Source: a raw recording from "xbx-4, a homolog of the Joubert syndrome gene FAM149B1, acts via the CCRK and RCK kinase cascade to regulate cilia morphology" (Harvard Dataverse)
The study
XBX-4 is the worm homolog of the Joubert syndrome protein FAM149B1. The authors filmed GFP-tagged XBX-4 in sensory cilia of living worms, wild type or mutant for dyf-18, which encodes the worm CCRK kinase. The collection covers amphid and AWA cilia in the head and phasmid cilia in the tail, and was made for kymographs and particle velocity measurements. It includes recordings the authors filed as not moving or discarded, so movement should not be assumed.

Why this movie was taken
It is one of several dyf-18 mutant phasmid recordings; wild-type phasmid movies are the comparison. It shows a live worm's tail. Grey is GFP::XBX-4, expressed from the xbx-4 promoter (promoter and tag order inferred from the file name); dendrites and tissue autofluorescence may also appear. Single plane, one channel (488 nm), full field 512 x 512 px at 0.133 µm per pixel (about 68 µm across), 154 frames 0.301 s apart, 0 to 46.0 s. No stimulus is recorded; age, immobilisation and orientation are unknown. Lightly smoothed, fixed contrast with gamma 0.5; the brightest areas may clip. No bleach, drift or focus correction was applied for this version.

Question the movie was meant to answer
Where is GFP::XBX-4 in the phasmid cilia of a dyf-18 mutant, and does any of the signal move along them; if so, in which direction and how fast?

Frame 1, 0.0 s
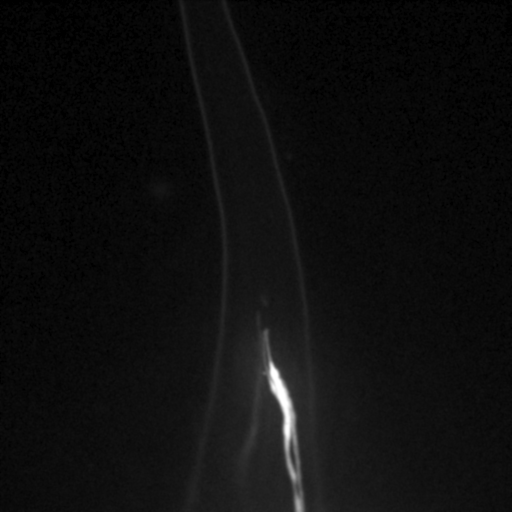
The phasmids are paired sense organs in the worm's tail. On each side, the PHA and PHB neurons send dendrites backward, and each dendrite ends in a cilium that reaches toward a pore in the cuticle and samples chemicals outside. In wild-type cilia, intraflagellar transport (IFT) trains are known to carry material outward on kinesin-II and OSM-3 and back on dynein, at around 1 µm/s. The CCRK kinase DYF-18 helps control cilium length and motor behaviour, so this experiment asks where XBX-4 goes without it, and whether it still travels.

Here the tail narrows toward its tip, and one phasmid bundle is in focus. Two GFP::XBX-4-filled processes, probably the PHA and PHB dendrites, run side by side toward the tip and merge into a very bright stretch about 10 µm long. Beyond it, finer and much dimmer strands continue for about 5 µm, probably the cilia or their outer parts. XBX-4 therefore enters these strands but is far more abundant just proximal to them. The ciliary base is not marked, so the bright stretch could be swollen dendrite endings, proximal cilia or both, and clipping hides its internal structure. A fainter process beside it is probably the opposite phasmid, out of focus. One frame cannot show transport.

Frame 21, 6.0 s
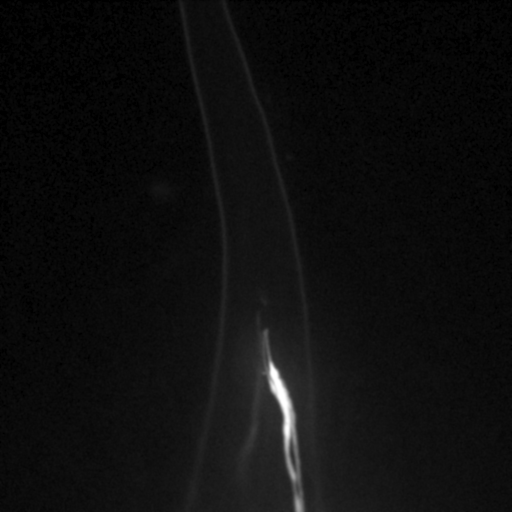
The phasmid neurons keep GFP::XBX-4 in the same arrangement over these 6 s: the pool in the very bright stretch, the two dendrites feeding into it and the finer distal strands all hold their shape and extent. The distal strands look slightly dimmer along part of their length, but this is too small to separate from flicker, bleaching or a slight focus change, and no distinct particle can be followed along them.

This steadiness does not rule out transport. At the roughly 1 µm/s known for wild-type IFT, a train would cross the 5 µm strands in about 5 s, and balanced outward and return traffic would leave the overall distribution unchanged. XBX-4 could equally be held in place or diffusing. In the bright stretch, clipping would also hide small moving particles. The tail itself barely moves, so any sustained displacement of signal along a strand later would more likely reflect transport than body movement.

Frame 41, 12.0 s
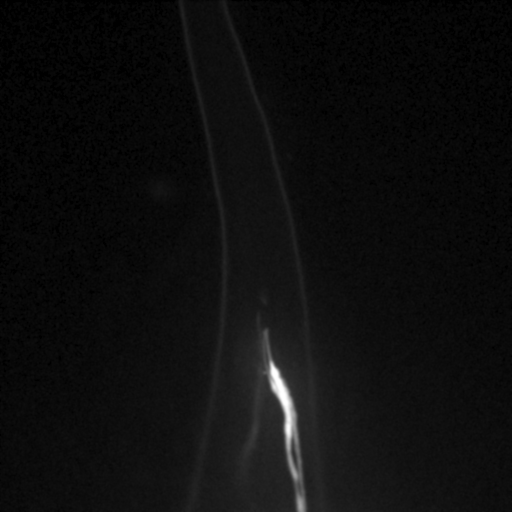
The phasmid neurons still hold GFP::XBX-4 in the same places: the large pool in the bright stretch, the two dendrites leading into it and the dimmer distal strands, which neither lengthen nor shorten. No single spot of XBX-4 can be followed toward the tip or back by eye. Over the first 11 s, however, faint brightness fluctuations along the brighter strand tend to appear near its end first and nearer the pool later, with delays that fit movement toward the base at about 1.5 to 2 µm/s. This is a tentative sign of return traffic, resting on variations of a few per cent.

The one visible displacement is mechanical. In under a second, at about 11 to 12 s, the dendrites move sideways by about 0.2 µm, the bright stretch by 0.1 to 0.2 µm and the strand ends hardly at all, and the nearby body wall shifts the same way. The worm is probably flexing its tail slightly, carrying the neurons along, so this is not XBX-4 travelling.

After 12 s, the pattern fits a largely stable pool, perhaps bound or exchanging by diffusion, with sparse or dim transport possible within it. Whether loss of DYF-18 causes the proximal enrichment needs the wild-type comparison.

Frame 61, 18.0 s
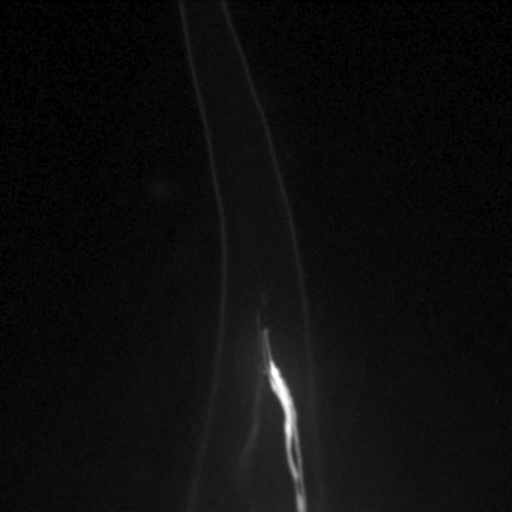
The phasmid neurons keep GFP::XBX-4 where it was, with no visible net shift between the dendrites, the bright stretch and the distal strands, and the tail hardly moves. The strands look slightly dimmer, as do parts of the bright stretch and the out-of-focus process. A loss shared across compartments fits bleaching or a small focus change better than XBX-4 leaving the cilia.

One further structure persists: a much fainter segment lies about 2 µm beyond the end of the brightest strand. It stays in place, so it is not a particle travelling toward the tip. It may be an outer ciliary segment leaving the focal plane, or part of the opposite phasmid, so the visible strand end may not be the true ciliary tip.

After 18 s, a large pool that is bound or exchanging evenly remains the simplest reading. Small moving particles could still be hidden beneath it, so the absence of transport is not established.

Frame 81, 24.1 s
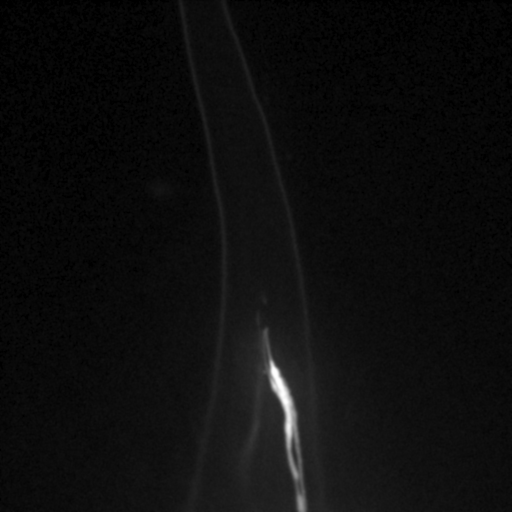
The phasmid neurons keep GFP::XBX-4 in the same compartments, with no visible net movement of the pool. The two dendrites, the bright stretch and the distal strands keep their positions and lengths, and the tail is almost still. One of the two distal strands is a little fainter and harder to separate from its neighbour, but no spot of XBX-4 travels out of it in either direction, so slight defocus or bleaching is the likelier cause.

The faint segment beyond the strand ends also stays put, as does a fainter spot about 4 µm past them. Fixed pieces in a broken line could be outer cilia crossing the focal plane, or parts of the opposite phasmid, so ciliary length in this mutant cannot be read from the visible strand ends.

By 24 s, XBX-4 is probably mostly retained or exchanging locally. Weak, balanced transport could still be hidden within this steady pattern.

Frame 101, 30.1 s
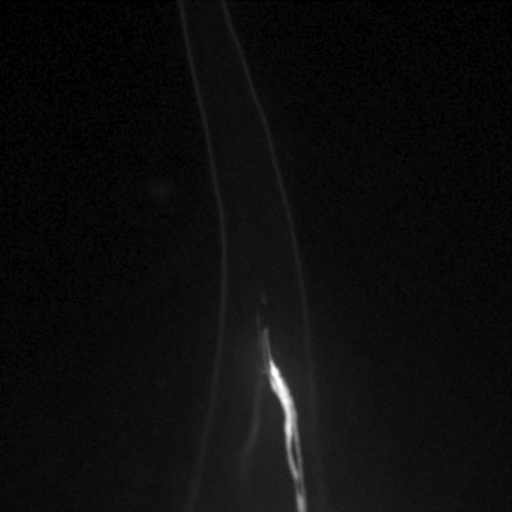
The phasmid neurons still hold GFP::XBX-4 in the same dendrites, bright pool and distal strands, with no net redistribution after 30 s. Within the strands, the brighter one has dimmed slightly, while its weaker neighbour, which had been fading into it, holds its brightness and is again distinguishable along most of its length. The out-of-focus process, probably the opposite phasmid, becomes no clearer and keeps dimming by a few per cent along with the pool and the surrounding tissue.

That shared dimming is what bleaching would do, and it accounts for most of the change. The different behaviour of the two strands is too small to assign: a slight tilt of the tail, which brings one cilium nearer the focal plane than the other, is as likely as a little XBX-4 entering the weaker strand. No spot can be followed by eye along either strand, and the strand ends stay put, so there is no sign of ciliary growth or shortening. Mostly retained or locally exchanging XBX-4 remains the simplest reading for the bulk of the signal, but faint IFT-like traffic is not excluded.

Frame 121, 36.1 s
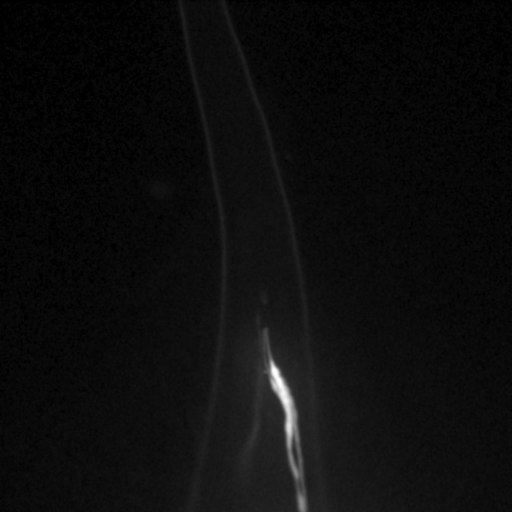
The phasmid neurons again keep GFP::XBX-4 in the same dendrites, bright pool and distal strands, with no net redistribution toward the tip or back. The weaker strand partly blends into its neighbour again near the end, reversing the small gain in clarity at 30 s. A change that comes and goes like this favours slight shifts in focus over XBX-4 entering or leaving that cilium.

The dendrites have stepped sideways by about another 0.1 µm, at about 32 s, while the strand ends stay fixed. The step is in the same direction as the flex at 12 s, so the tail has bent a little further and not relaxed. The cilia are probably anchored near the cuticle, so the dendrites move more than the tips.

The pool, the strands, the opposite process and the surrounding tissue have all lost roughly 15 to 30% since the start, as expected from bleaching. A steady distribution can still hide traffic. Over these 36 s, faint fluctuations along the brighter strand fit signal moving both ways, toward the base at about 1.6 µm/s and, less clearly, toward the tip at about 1.0 to 1.2 µm/s. Other dynein-linked IFT proteins run at about 1.2 µm/s outward and 1.1 to 1.3 µm/s back in distal segments of wild-type worm cilia [PMC3112216]. The likeliest picture is therefore a large retained or locally exchanging pool with a little IFT-like traffic, but no single particle can be followed and the weaker strand gives no clear answer.

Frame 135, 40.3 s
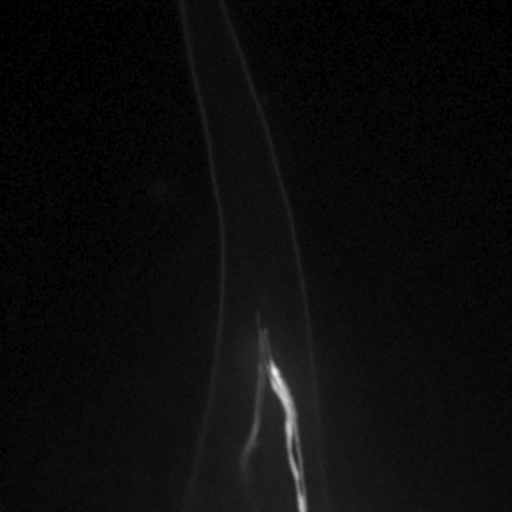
The focal plane has moved deeper into the tail, nearer the opposite phasmid; its neurons have not gained XBX-4. A first small step at about 38.2 s brightens the opposite process and the proximal dendrites. A larger one at 40.3 s brightens and sharpens the opposite process along its whole length together, with no front or spot travelling along it, while the first phasmid's bright pool dims and the tail outline widens, as it would nearer the middle of the body. An immobile speck outside the worm blurs in the same steps, and the first phasmid's dendrites do not shift sideways. Refocusing or drift of the preparation is therefore more likely than a movement of the tail. Bleaching or exchange between the two organs would not explain this combination.

The opposite process can now be traced past the first bundle into the faint segment beyond its strand ends. That segment, left ambiguous earlier, therefore most likely belongs to the opposite phasmid, so it does not show that the first bundle's cilia extend further.

This second phasmid also steps from a thicker, brighter proximal part to a finer, dimmer distal strand, at about the same level as the first. Proximal enrichment of XBX-4 is thus probably shared by both sides, though only wild type can show whether it reflects loss of DYF-18. This focus change would also confound intensity measurements here.

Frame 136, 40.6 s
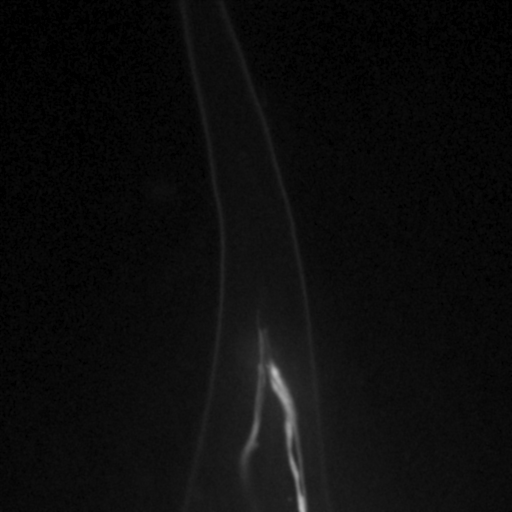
The focal plane moves further toward the opposite phasmid within this single 0.3 s step, bringing that organ into better focus while the first one blurs. The opposite process sharpens and brightens over more than 10 µm at once, and the first bundle's pool and its own distal strands dim together. IFT at about 1 µm/s would carry XBX-4 only about 0.3 µm in this time, so neither transport nor bleaching explains the change.

The sharper view strengthens the case that the opposite phasmid also steps from a thick, XBX-4-rich proximal part to a finer distal strand about 5 µm long. That strand lies within about half a micrometre of the first bundle's weaker strand, so the two organs' cilia overlap in this view. The faint segment beyond continues the line of the opposite strand, but it dims as the opposite process brightens. A tilted cilium that leaves the plane toward its end would explain both, so the segment is probably the outer part of an opposite-side cilium lying at an intermediate depth.

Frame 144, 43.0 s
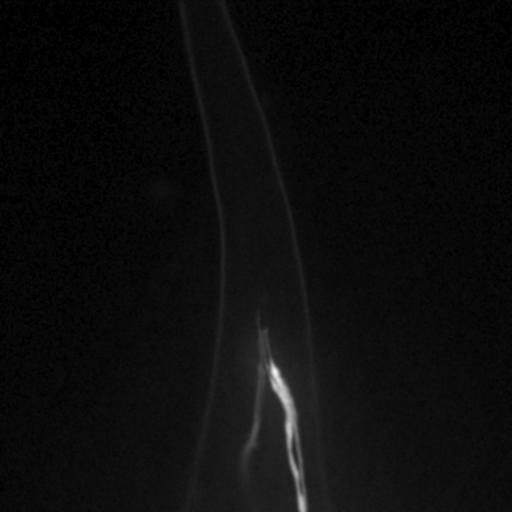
The focal plane returns toward its earlier depth, so the first phasmid comes back into focus and the opposite one leaves it; neither organ is likely to have gained or lost XBX-4. The change is small until about 42 s and largest in the last 0.3 s step, when the first bundle's pool, dendrites and brighter distal strand sharpen together as the opposite process fades. The tail outline also narrows slightly, undoing its earlier widening. Bleaching cannot restore signal, and IFT at about 1 µm/s could not refill more than 10 µm of neuron in one step.

The distal strands reappear with the same ends, so the cilia show no sign of shortening. The faint segment beyond them brightens again while both organs are only half in focus, as it did on the way in at 40 s. This fits an outer piece of an opposite-side cilium lying between the two organs in depth. No XBX-4 particle can be followed by eye along any strand.

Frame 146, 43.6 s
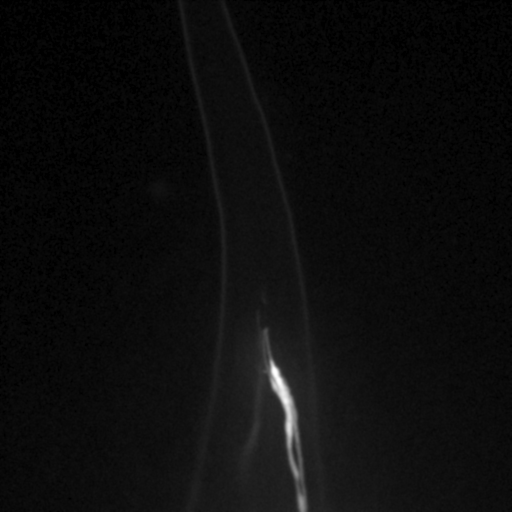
The focal plane continues back to the first phasmid, carrying the opposite one further out of focus while the first phasmid's pool of GFP::XBX-4 brightens. Most of the change comes in the first 0.3 s. The opposite process fades along its whole length at once and the tail outline narrows again, so this is still a focus change and not XBX-4 leaving or entering cilia.

The refocusing helps to separate the cilia. The broader strand overlapping the first bundle fades with the opposite process, supporting its assignment to that organ. What remains are two fine, closely spaced strands from the first pool, converging near their ends and probably the PHA and PHB cilia.

The faint segment beyond them fades again as the first bundle sharpens, as expected for a piece lying between the two organs in depth. The more distant spot instead becomes clearer together with the first bundle, so it lies at that bundle's depth and may belong to its outer cilia or to the tissue around them. A tiny side projection at the pool's distal end, of unknown identity, also becomes clearer. No XBX-4 particle can be followed by eye along either strand.

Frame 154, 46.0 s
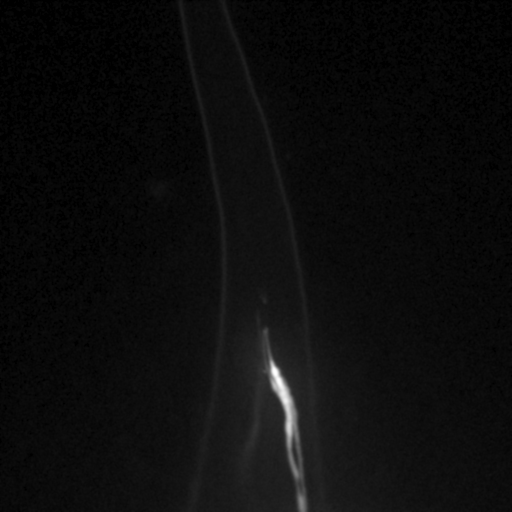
With the focus back on the first phasmid, its neurons hold GFP::XBX-4 in the same dendrites, proximal pool and fine distal strands as before. The strands look marginally fainter, but their ends do not move and no single particle can be followed. The small side projection softens a little without moving, as expected from a slight focus change.

After 46 s, XBX-4 clearly remains able to enter the distal strands without DYF-18, but most of it lies just proximal to them. The same strand ends returned after the refocusing, so there is no sign of growth or shortening. A bound or locally exchanging pool explains the bulk of the signal. The faint two-way fluctuations along the brighter strand before about 38 s suggest that some XBX-4 also travels at IFT-like speeds. The focus shifts since then change whole strands at once, so they say nothing about transport.

In two wild-type recordings from the same collection, XBX-4 is likewise most abundant in a swelling proximal to finer, dimmer strands. Proximal enrichment in itself is therefore not a result of losing DYF-18.

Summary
The tail's two phasmid organs sense chemicals through the cilia of PHA and PHB, which in wild type are built and maintained by IFT. In this dyf-18 mutant, GFP::XBX-4 fills two neighbouring dendrites, probably PHA and PHB, and concentrates in a bright stretch about 10 µm long. It continues more weakly into fine strands about 5 µm long, probably cilia or their outer parts. From 0 to about 38 s this arrangement stayed put, apart from two small sideways flexes of the dendrites in the same direction (about 0.2 µm at 11 to 12 s and 0.1 µm at 32 s) and a shared dimming of roughly 15 to 30%, consistent with bleaching. From about 38 to 44 s the focal plane moved in steps toward the opposite phasmid and back. An immobile speck outside the worm blurred in the same steps and the dendrites did not move sideways, so this was probably refocusing or drift of the preparation and not a movement of the tail. Whole processes changed brightness together, so it was not transport. By 46 s the same strand ends were back, with no sign of growth or shortening. Most XBX-4 behaves as a bound or locally exchanging pool, with tentative signs of a little two-way traffic.

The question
The movie answers this partly. Without DYF-18, GFP::XBX-4 is in the dendrites, most abundant in the bright proximal stretch and weaker in the distal strands (0.0, 18.0, 36.1 and 46.0 s). The frame at 40.6 s shows a similar proximal-to-distal step in the opposite phasmid. The ciliary base is unmarked, so how much of the bright stretch is cilium is unknown. Two wild-type recordings from the same collection also show a proximal swelling richer in XBX-4 than the strands beyond it, so the enrichment itself is not caused by losing DYF-18.

No single particle can be followed along a strand. Before 38 s, faint fluctuations along the brighter strand nevertheless fit movement in both directions: toward the base at about 1.6 µm/s and, less securely, toward the tip at about 1.0 to 1.2 µm/s. The body wall shows no such two-way pattern, and the weaker strand gave no clear result. These speeds are near those of other IFT proteins in wild-type distal segments, about 1.2 µm/s outward and 1.1 to 1.3 µm/s back [PMC3112216]. The evidence is statistical and comes from one strand, so slow-moving, sparse or pool-hidden XBX-4 remains untested, and a change in speed caused by losing DYF-18 cannot be judged.

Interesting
1. XBX-4 drops sharply where the bright stretch meets the strands, at least sixfold within about 2 µm in the first bundle. Two other dyf-18 recordings show about fivefold drops, whereas two wild-type recordings fall only two- to threefold over a similar distance. Losing DYF-18 may therefore leave less XBX-4 in the outer cilium relative to the base, but the animals are few, the brightest areas clip and focus differs. Measuring unclipped profiles against a transition-zone marker in many animals would test it.

2. The bright stretch and strands together span about 15 µm, longer than the roughly 8 µm reported for PHA and PHB cilia [PMC11043347]. A wild-type animal shows a similar total span, with its brightest swelling about 8 to 9 µm from the tip, so the bright stretch probably includes dendrite. Loss of dyf-18 lengthens cilia in other worm neurons [PMC9391949], so longer cilia here are not excluded. A basal-body marker with z-stacks in both genotypes would settle the boundary.

3. A tiny side projection at the pool's distal end stays in place in most frames, and the opposite process shows a small bump more proximally at 40.6 s. Similar small projections flank the swelling in one wild-type animal, so they are probably not specific to the mutant. They could be membrane outgrowths, possibly shedding sites, or overlapping structures. Membrane-labelled z-stacks or electron microscopy could distinguish these.

